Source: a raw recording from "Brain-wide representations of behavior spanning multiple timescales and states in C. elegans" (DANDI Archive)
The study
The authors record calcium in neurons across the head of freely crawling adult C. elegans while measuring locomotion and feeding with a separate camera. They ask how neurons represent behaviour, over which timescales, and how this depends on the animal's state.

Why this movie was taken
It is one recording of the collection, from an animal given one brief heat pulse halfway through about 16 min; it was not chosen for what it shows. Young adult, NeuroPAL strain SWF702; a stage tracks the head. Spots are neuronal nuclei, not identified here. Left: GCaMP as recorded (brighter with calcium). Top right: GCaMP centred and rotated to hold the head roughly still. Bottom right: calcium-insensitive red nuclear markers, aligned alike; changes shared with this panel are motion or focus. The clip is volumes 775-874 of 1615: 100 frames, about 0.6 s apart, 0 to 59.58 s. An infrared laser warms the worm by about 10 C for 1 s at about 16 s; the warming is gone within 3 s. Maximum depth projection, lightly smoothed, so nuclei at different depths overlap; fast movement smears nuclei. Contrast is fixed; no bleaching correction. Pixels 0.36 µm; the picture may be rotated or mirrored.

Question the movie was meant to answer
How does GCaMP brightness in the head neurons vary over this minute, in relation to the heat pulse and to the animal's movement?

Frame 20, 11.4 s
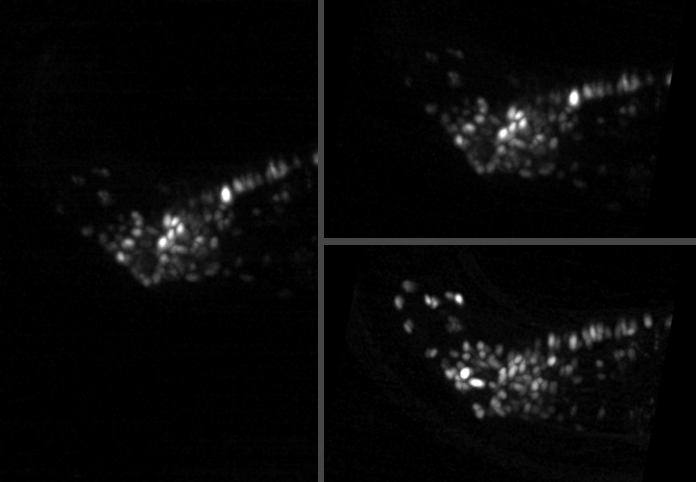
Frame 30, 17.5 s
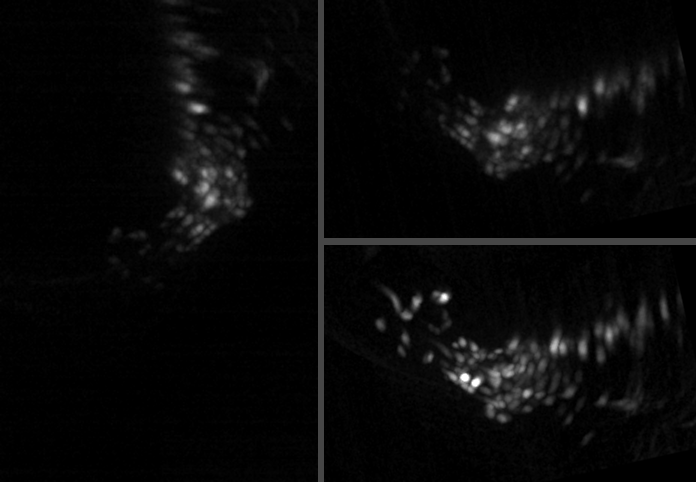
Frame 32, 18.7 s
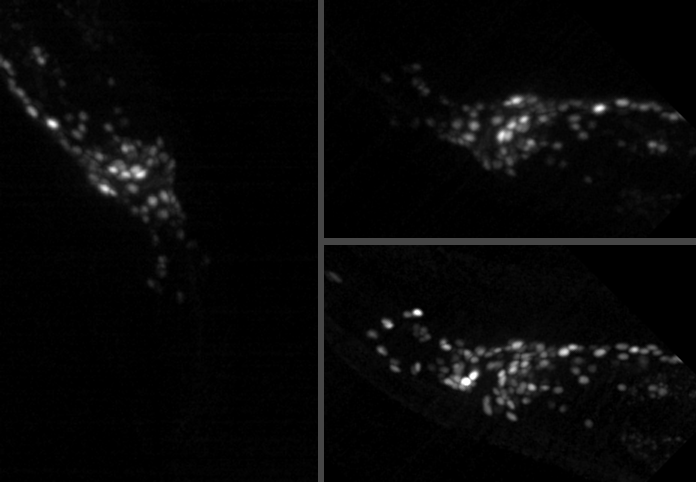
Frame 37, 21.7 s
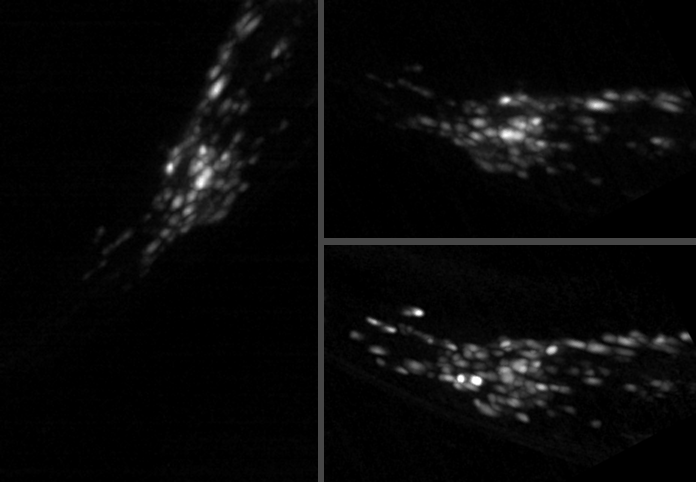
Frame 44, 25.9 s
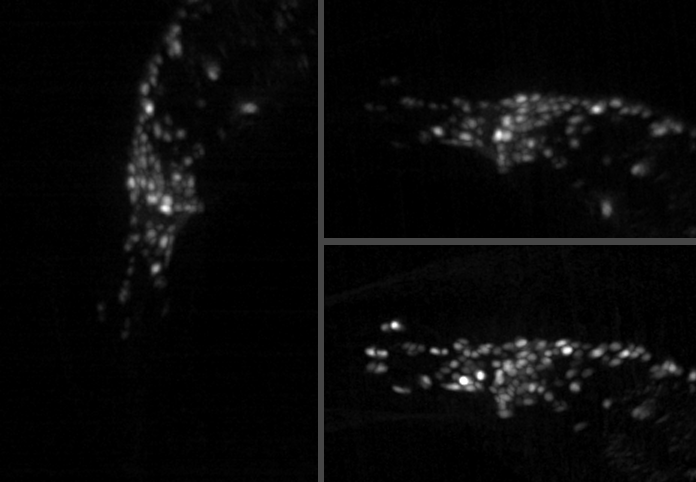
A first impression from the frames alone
Reversal-linked neurons behave like a slow state variable rather than a readout of instantaneous velocity. Frames with the tracking record: these neurons stay near full brightness from 11.5 to 16 s, when the worm only drifts backward. They fade over several seconds after the heat-time reversal ends (22.9 s), barely respond to the 2.4 s reversal (34.3-36.7 s), and recover over about 2-7 s in the long reversal from 42.7 s. Established: slow indicator kinetics and AVA-like ramping explain part of this. Inference: the signal may integrate backward drive, or report commitment to a long reversal, so that short and long reversals differ in the network. The display ceiling hides peaks, and there are few events.

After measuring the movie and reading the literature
Slow reversal neurons: real, already known, cause untested
Five bright spots in one worm's head stay lit while it backs up or pauses and take seconds to fade or recover, as reversal neurons are known to do, and one brief reversal cannot show whether the worm's brain treats short and long reversals differently.

First, the limits. The tests that would settle the interpretation could not be run: nuclear indicator kinetics in these cells, velocity at frame rate, many reversals, and identified 3D traces. The held-out test that could be run did not favour the state reading.

When C. elegans backs up, command neurons turn on. The first reader saw such spots stay lit while the worm drifts, fade over seconds, barely react to a brief reversal, and recover slowly in a long one.

That is there. I registered all 100 frames on the calcium-insensitive red channel and measured green/red in five nuclei. All five held their level at 11.5-16 s, three of them clear of the display ceiling. The worm was still moving slightly backward then. All five faded with half-times of 1.8-5.4 s and recovered with half-times of 3.6-7.9 s. The brief reversal gave a small rise, clear in three of five, above anything at nine pseudo-onsets. A control nucleus stayed flat. Comparable slow nuclei occur in four of five other worms, with candidates selected for brightness late in reversals.

Slow rather than instantaneous is supported in sample: velocity through a 1.5 s filter explains 0.25-0.45 of variance, a slowly filtered reversal signal 0.66-0.86. But slowly filtered velocity reaches 0.67-0.82, and when one half of the minute predicts the other no input wins, with several negative scores. A state variable and a filtered velocity cannot be told apart here; the reader's own refuter is largely met.

Commitment is unproven. At matched time after onset, the one short reversal rose more than the one long reversal (0.19 against 0.01, five of five nuclei), opposite to the prediction, but moving the long onset by two frames reverses this. In other worms short reversals mostly rose less, the predicted direction, but they began from already raised brightness. The simplest reading is that the brief reversal ended before a slow signal could rise.

Could processing create it? Depth projection mixes neighbours and could blur time courses of single cells; clipping flattens two of five traces; 3 s velocity averages handicap velocity models; the one-minute excerpt leaves four reversals. None makes slow changes in green alone while red stays steady.

Inference: AVA-like command neurons seen through slow nuclear calcium. AVA's integrator-like relation to backward velocity is published (PMC8439659), and its calcium is used as a command-state readout (PMC7014571). GCaMP7f can mimic integration. The source paper was not readable. I leave nothing established as new; a spread of recovery times among five nuclei in one reversal is only a lead.

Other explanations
(a) Indicator/nuclear calcium kinetics on a fast command: decisive test is measured nuclear GCaMP7f kinetics in these cells; cannot be run here. Needs tau of 4-14 s. Not excluded; about 0.4.
(b) Neural leaky integration of backward drive: decisive tests are frame-rate velocity and many reversals; only 3 s means and 4 reversals exist here. Rectified backward speed was the worst input (0.48-0.68), while signed velocity did as well as any input held out. About 0.33.
(c) Commitment or a different network state in long reversals: predicts a steeper early rise in long ones. In the only matched pair the opposite is seen (0.19 short, 0.01 long), but a 1.2 s timing change reverses it. In other worms short bouts rose less (16049380: -0.15, 0.02 against 0.25-0.66; 16049384: -0.23 to 0.06 against 0.22-0.50 in 3 of 4 nuclei; 16049365: -0.01, 0.10 against 0.02-0.28). That is the predicted direction, but those short bouts start high, and in 16049380 are slower too. Neither shown nor excluded; about 0.12.
(d) Motion, focus, bleaching: red does not follow the pattern, a control nucleus is flat, brightness recovers late. About 0.03. A dip of 0.14-0.37 at the heat pulse in all 5 nuclei may be blur or thermal dimming, so that reversal gives no usable onset slope.

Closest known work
Nearest opened: PMC8439659 (Hallinen 2021). Same: identified AVA is active in backward movement of freely moving worms and the derivative of its activity correlates with negative velocity, attributed also to Kato 2015; that is integrator-like ramping. Differs: identified cells, GCaMP6s, no heat pulse, no short/long comparison in the passages read. What is left as new: nothing established.
PMC7014571 (opened; Kaplan 2020). Same: rising plus high AVA calcium is used to define the reversal command state; slow dynamics set motor states. Differs: that use is in immobilised worms; no filter-versus-integrator test in the passages read.
PMC8570696 (opened; Sordillo & Bargmann 2021). Same: AVA, RIM, AIB active in reversals; RIM outputs lengthen reversals; says pure reversals and reversal-omegas differ in kinetics and circuit needs. Differs: genetics and behaviour, not calcium onset slopes.
PMC9882198 (opened). Same platform and encoding model; topic is serotonin.
PMC11457936 (opened). GCaMP7f is slower than GCaMP8f and can show 'apparent signal integration'; differs: not measured in these nuclei.
PMC13277833 (opened). Integrators ADA/AVH/PVQ, same indicator; different cells and stimulus.

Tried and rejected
Brightest-pixel index: followed reversals but red moved too; replaced by registered nuclei. Row values at 23-26 s: tracking dropout (red normal, green gone; the nucleus is bright in frames 39 and 44), masked; a check's +1.2 s row half-decay is that artefact. Separate rise/decay constants: inconsistent, judged overfit. My first reading that the short reversal definitely rises more than the long one: withdrawn after the onset-shift test. One state input beating velocity: withdrawn after held-out fits. Two clean speed classes of nuclei: weakened by overlapping ranges. Pooling short/long slopes across worms: baselines unmatched in 4 of 4 other short bouts. The nucleus named 'ctrl' in a check stepped up around the heat pulse and was not used as a control.

